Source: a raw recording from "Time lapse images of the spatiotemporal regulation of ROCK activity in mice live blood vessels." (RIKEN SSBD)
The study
Subcutaneous arterioles of living mice were imaged by two-photon microscopy before and after focal laser ablation, using FRET biosensors for ROCK, ERK or PKA, or a smooth-muscle calcium sensor. Some mice received fasudil, hexamethonium, atropine or PBS.

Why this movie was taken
It is one of several ROCK-sensor recordings under hexamethonium, a ganglionic nicotinic receptor blocker (presumably given beforehand; dose unknown), alongside control, PBS and atropine recordings. Top: total sensor fluorescence (structure, not activity). Bottom: FRET/CFP ratio over its baseline median, blue 0.8, green 1.05, red 1.3 (higher = more ROCK activity); dim where signal is weak, grey where a detector saturated. One optical plane, 145 x 36 µm, 0.284 µm/pixel; 37 frames, 5.01 s apart, 0 to 180 s. Frames 1-10 are baseline; 11-12 are black. Ablation was inferred to fall in this pause and was not imaged; imaging resumes at frame 13 (60 s). The presumed target is 41% across, 30% down. The sensor is not specific to smooth muscle, channel identities are inferred, and the ratio is uncalibrated and unreliable in burned tissue and flowing blood. Focus and motion are uncorrected.

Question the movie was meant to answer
With hexamethonium given, do vessel shape and the ROCK ratio differ before and after focal ablation, and if so where and when?

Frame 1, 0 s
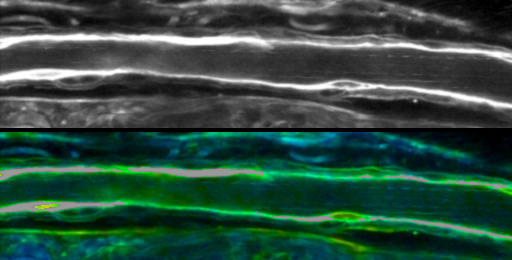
The vessel is a living subcutaneous arteriole cut lengthwise by the optical plane: two thin, bright walls enclose a lumen roughly 8 µm wide at one end and 11 µm at the other. In an arteriole, endothelium lines the lumen and smooth muscle wraps around it. The sensor cannot separate the two here. Fine streaks along the lumen fit blood cells moving during the scan, so the vessel is probably perfused.

Arteriolar smooth muscle contracts when calcium activates myosin light-chain kinase. RhoA–ROCK sustains that force by inhibiting myosin phosphatase, and sympathetic nerves can drive both. Hexamethonium blocks transmission in autonomic ganglia, so a constriction or ROCK rise after injury to the presumed target, in the upper wall, would favour local signalling or direct muscle responses over a reflex through ganglia. It would not exclude transmitter released from nerve endings at the wound.

For now the arteriole is at baseline: the walls are smooth and continuous, with no focal constriction, and readable wall sits near its own median ratio. Much of the wall saturates the detector, hiding its ROCK ratio. A spindle-shaped swelling in the lower wall, probably a cell body, reads slightly higher, but one frame cannot show whether that reflects greater ROCK activity.

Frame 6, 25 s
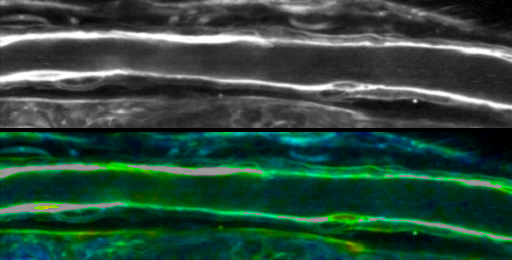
The arteriole widens slightly over these 25 s: both walls move outward and the lumen gains about 1 µm along the visible segment, with no constriction and no lasting ROCK change. Smooth muscle may have eased a little against the pressure inside, as in slow vasomotion, although a small shift of the optical plane could also widen the cut. Either way the change is far too small to signal a shift in tone. The readable wall stays near its baseline ratio, including beside the presumed target. Small changes in wall brightness come and go, as expected if tissue moves slightly through the optical plane.

The probable cell body in the lower wall keeps reading above its neighbours, peaking briefly at 20 s before falling back. That makes the offset a persistent local feature, but not a ROCK response: cell type, local optics or basal activity could all cause it. The lumen streaks change position and number between frames, supporting moving blood, though they give no flow rate.

This near-steady state sets the reference for the injury. It cannot show what hexamethonium itself did, since no pre-drug period is seen.

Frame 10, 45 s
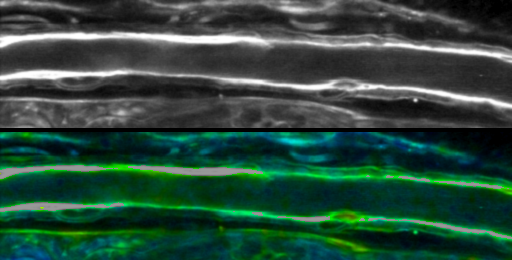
The arteriole reaches the injury without constricting and without a sustained ROCK trend. Its small widening partly reverses: by 45 s the wider end is back to its starting lumen width, while the narrower end stays about 1 µm wider than at 0 s. Tone therefore wanders only slightly, as in mild vasomotion or a small change of plane. The readable wall, including at the presumed target, stays near the baseline ratio. Any ROCK activity supporting resting tone is therefore probably steady, although the saturated stretches remain unreadable and a ratio normalised to its own baseline cannot show how high that activity is.

The probable cell body in the lower wall reads slightly higher at 45 s, but its outline changes at the same moment. A small shift through the optical plane could explain both, so this is not evidence of ROCK activation. Streaks in the lumen still come and go, including a long, faint one running parallel to the walls at 40 s, which continues to fit moving blood.

Against this reference, a later lasting narrowing of several micrometres, or a ratio rise that clearly exceeds this flicker, would be hard to attribute to spontaneous drift.

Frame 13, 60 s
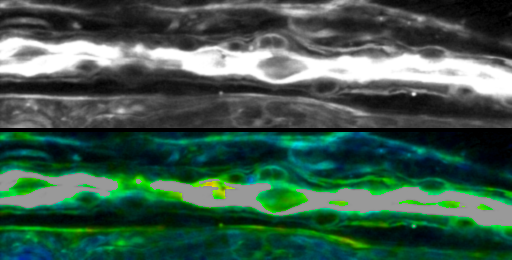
The arteriole has constricted strongly along the whole visible segment, within the 15 s spanning the presumed ablation. Its outer diameter has roughly halved over most of its length, and the open lumen has shrunk to slits, a spindle-shaped pocket about 20 µm from the presumed target and a smaller one at the far end of the other side. The walls are thicker and scalloped, as expected when contracting smooth muscle shortens around the lumen. Surrounding tissue stays recognisable and is drawn nearly 1 µm toward the vessel from both sides, which fits a real contraction rather than refocusing, though lost internal pressure could add to the collapse. Rounded profiles now bulge from the outer wall, including a pair about 20 µm from the target. They are probably cell bodies rounding up as the wall shortens: in an untreated recording from this study, cell outlines lying on the wall round up in the same way.

Contraction reaching up to about 85 µm from the target suggests spread of depolarisation or calcium between coupled wall cells, or transmitter release from local nerves. Coupled smooth muscle would be fast enough: calcium waves travel at roughly 0.16–3 mm/s in rat mesenteric arteries, depending on conditions [PMC6169741]. If hexamethonium was effective, a reflex through ganglia was not required.

ROCK's part is unresolved: the bunched wall now saturates almost everywhere. A small patch of higher ratio at the target may be burned tissue, and readable wall edges stay near baseline.

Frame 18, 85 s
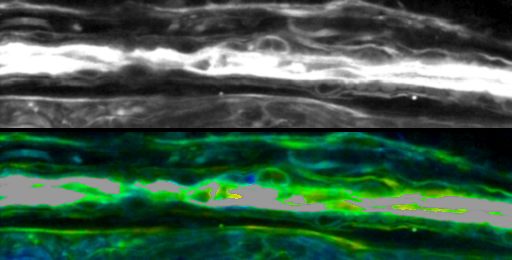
The arteriole passes its tightest point, and the two sides of the injury begin to differ. The spindle-shaped lumen pocket near the target fills in between 60 and 65 s and is largely closed by 70 s, while the segment across the injury narrows to about 5–7 µm in outer diameter by 70–75 s. From 80 s that segment starts to widen by about 1–2 µm and faint lengthwise seams appear in its bright core, probably lumen reopening as muscle yields. On the other side the far end is still closing at 85 s, though a seam forms nearer the target. A small dark gap opens beside the target, which could be injured wall separating or a fold.

The readable wall across the injury climbs gradually above its baseline ratio, most clearly from 75 s, so the rise follows the initial narrowing and overlaps the first loosening. ROCK could be prolonging force there. However, the tissue just above drifts upward by a similar amount, saturation hides most muscle, and one of the raised patches is the lower-wall cell body coming back into view, which already read high before injury. The rise is only suggestive.

A tiny spot on the outer wall beside the target reads well below baseline, probably damaged tissue. A row of rounded profiles emerging below the wall is probably smooth muscle cells cut across, bunched by the contraction.

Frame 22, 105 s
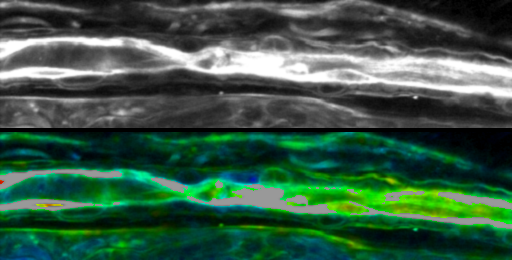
The arteriole relaxes unevenly: one side of the injury springs open while the other continues to loosen slowly and the target stays tight. On the fast side a slit between the walls widens from 85 s, fastest between 95 and 105 s, into a lumen that tapers shut just before the target. The far end of that side is tightest at about 90 s, so it opens last but quickly. The wall there thins and unfolds, as expected when smooth muscle yields to internal pressure. Muscle relaxation as calcium falls, returning arterial pressure, or both could drive this. If this is the upstream side, blood may be refilling it against a blockage, but flow is not established. The seam seen there at 85 s was therefore reopening lumen, not just folded wall.

Across the injury, outer diameter grows by only about 1 µm, and the core dims steadily enough to read. Its ratio is now at its highest, some 8% above baseline, although the wall edges are raised by only about 2–5%. ROCK activity could be slowing relaxation there, but the dimming core probably already includes lumen, and saturation still selects which tissue can be read. In the reopened segment the wall is near baseline far from the target, but nearer to it the ratio has slipped about 5% below its pre-injury value. The small low-ratio spot on the outer wall beside the target also grows, which fits spreading damage.

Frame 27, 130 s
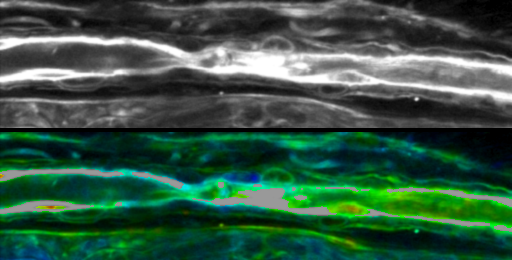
The arteriole now relaxes on both sides of the injury, leaving a short contracted plug near the target. The segment that reopened first keeps its lumen, about 7 µm wide, apart from a brief narrowing near 115 s. Nearby tissue does not shift with it, so a passing pressure fall or recontraction is more likely than bulk motion. Its lumen also extends closer to the wound. Changing streaks inside it at 120–130 s fit blood cells, though not necessarily through-flow. Across the injury, the core dims gradually and the walls become thinner and separate lines, clearest by 125–130 s, as expected if smooth muscle lengthens and a lumen begins to refill.

At the plug, muscle contraction, damaged wall or a clot could all keep the vessel shut.

The segment across the injury still reads above baseline but is already declining as it loosens. Raised activity may outlast peak contraction, but much of the readable signal now lies in a probable lumen, where the ratio is unreliable. On the first-reopened side the wall within about 25 µm of the target keeps falling, to roughly 7% below its pre-injury ratio, whereas wall farther away stays near baseline. That gradient could mean ROCK activity dropping close to the wound, or damage to the cells or sensor there. The target's core remains saturated.

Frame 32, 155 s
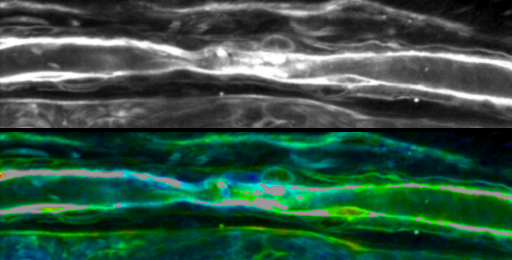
The arteriole keeps relaxing across the injury, and its contracted plug begins to loosen. The segment there widens steadily, by about 1–2 µm, to roughly 9–12 µm in outer diameter. Its interior continues to clear, and the opening reaches back toward the target. Lengthening smooth muscle probably lets pressure unfold the wall. Near the target, the dense core breaks into patches, but no continuous channel appears.

Through-flow is still unproven, and blood seems almost stagnant. In the segment that reopened first, bright bodies 2–3 µm across appear from 140 s. One apparently creeps about 4 µm toward the injury between 140 and 145 s, under 1 µm/s, and its size suits platelets or a small clump. Across the injury, round dark profiles about 5 µm wide linger from 130 to 150 s. They change position and number between frames, which fits slowly shifting blood cells better than nuclei fixed in the wall. The first-reopened lumen narrows briefly again at 150 s.

The raised ratio across the injury falls toward baseline as the interior clears. Declining ROCK activity would fit relaxation, but loss of wall signal from the optical plane could produce the same fall. The wall edges there are only about 2–4% above baseline. Beside the plug on the other side, readable wall sinks to about 10% below its pre-injury ratio, so lasting strong ROCK activation is not evident anywhere that can be read.

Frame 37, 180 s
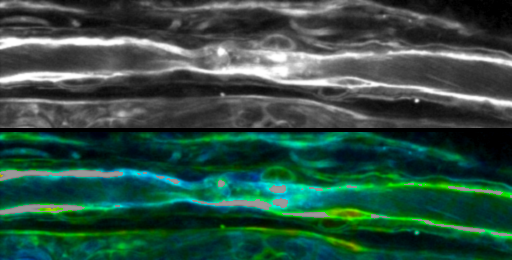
The arteriole probably regains flow near the end of this interval. Until 170 s its lumen across the injury holds rounded, blotchy profiles that fit slow or stalled blood cells. By 175 s those contents become smooth, and fine streaks return on the first-reopened side, with a faint one across the injury; by 180 s thin slanting streaks are clear on both sides, as moving cells would leave. Motion returning on both sides within about 5 s suggests that blood is passing the plug, although a side branch could supply either side and no open channel is visible in this plane.

The plug's dense core shrinks fastest over the same 5 s, from 170 to 175 s, fitting muscle relaxation, unfolding or partial clot release, but the neck stays narrow.

The ratio inside the lumen drops by 180 s, after its contents change, while the nearby wall across the injury stays slightly above baseline. Part of the earlier raised ratio was therefore probably stagnant lumen contents, further weakening it as evidence for ROCK. On the other side, wall within about 25 µm of the target ends about 11% below its pre-injury ratio, while wall farther along is little changed. The clear response under hexamethonium is rapid, largely reversible constriction; ROCK's contribution remains unresolved.

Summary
An arteriole balances smooth-muscle force against blood pressure: calcium starts contraction, and ROCK can prolong it by restraining myosin phosphatase. From 0 to 45 s this vessel is open, its lumen wandering by only about 1 µm and its readable wall near the baseline ratio. By 60 s, after the unimaged ablation, the whole visible segment has constricted to slits, and by 70 s the lumen pocket near the target is largely closed. Such rapid spread probably reflects electrical or calcium signalling between wall cells, local transmitter release, or both; lost pressure may have helped.

Relaxation is uneven. Across the injury the vessel is tightest at 70–75 s, then widens slowly and almost steadily from 80 s to the end. The other side stays closed longer, but springs open between 85 and 110 s. By 180 s this fast side is close to its original width except near the target, and the slow side remains narrower. Between them, a short plug loosens but keeps a narrow neck. Lumen contents look nearly stagnant until about 170 s, then streaks return on both sides by 175–180 s, so flow has probably resumed, by an unknown route.

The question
Partly. Vessel shape clearly differs: compare 45 s with 60–85 s for constriction along the segment, then 130 and 180 s for recovery except at the target. The ROCK answer is unclear. Across the injury the ratio climbs from about 75 s, is highest around 90–105 s when the vessel is already loosening, and then declines. Much of that signal comes from probable lumen contents, and the wall edges rise by only a few percent. On the other side, wall within about 25 µm of the target falls progressively, from near its baseline value at 60–65 s to about 11% below it at 180 s. Saturation hides most contracted muscle. Untreated and vehicle-injected recordings from the same study also constrict by their first frames after injury and later reopen. Constriction evidently occurs with hexamethonium given, but so few recordings cannot show whether the drug altered its size or speed.

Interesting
First, the two sides reopen differently: one slowly from 80 s, the other later but abruptly. Arterial pressure may force open the upstream side, or muscle may recover unevenly. The difference is clear, its cause is not. Plasma dye with line scans would give flow direction; calcium imaging would test muscle recovery.

Second, the ratio falls next to the plug on one side while wall farther along that side stays near baseline at similar brightness, which argues against general photobleaching. Another hexamethonium recording shows a similar fall near its target, and low-ratio tissue also borders the wound in the vehicle recording, so the drug is not obviously needed. ROCK activity may fall close to damage, but dying cells, altered sensor or a shifted plane could mimic this. My confidence in a ROCK change is low. A non-responsive sensor, unsaturated imaging and fasudil would test it.

Third, a rounded profile on the outer wall about 20 µm from the target is absent at 45 s, present in the first frame after injury at 60 s and still there at 180 s, when nearby wall has largely relaxed. In the untreated recording, cells on the outer wall round up during constriction and mostly flatten again, so this may be a cell that failed to recover, blebbed, or was lifted with adventitia. Its persistence is clear, its identity a guess. Z-stacks with membrane, nuclear and cell-death markers would help.

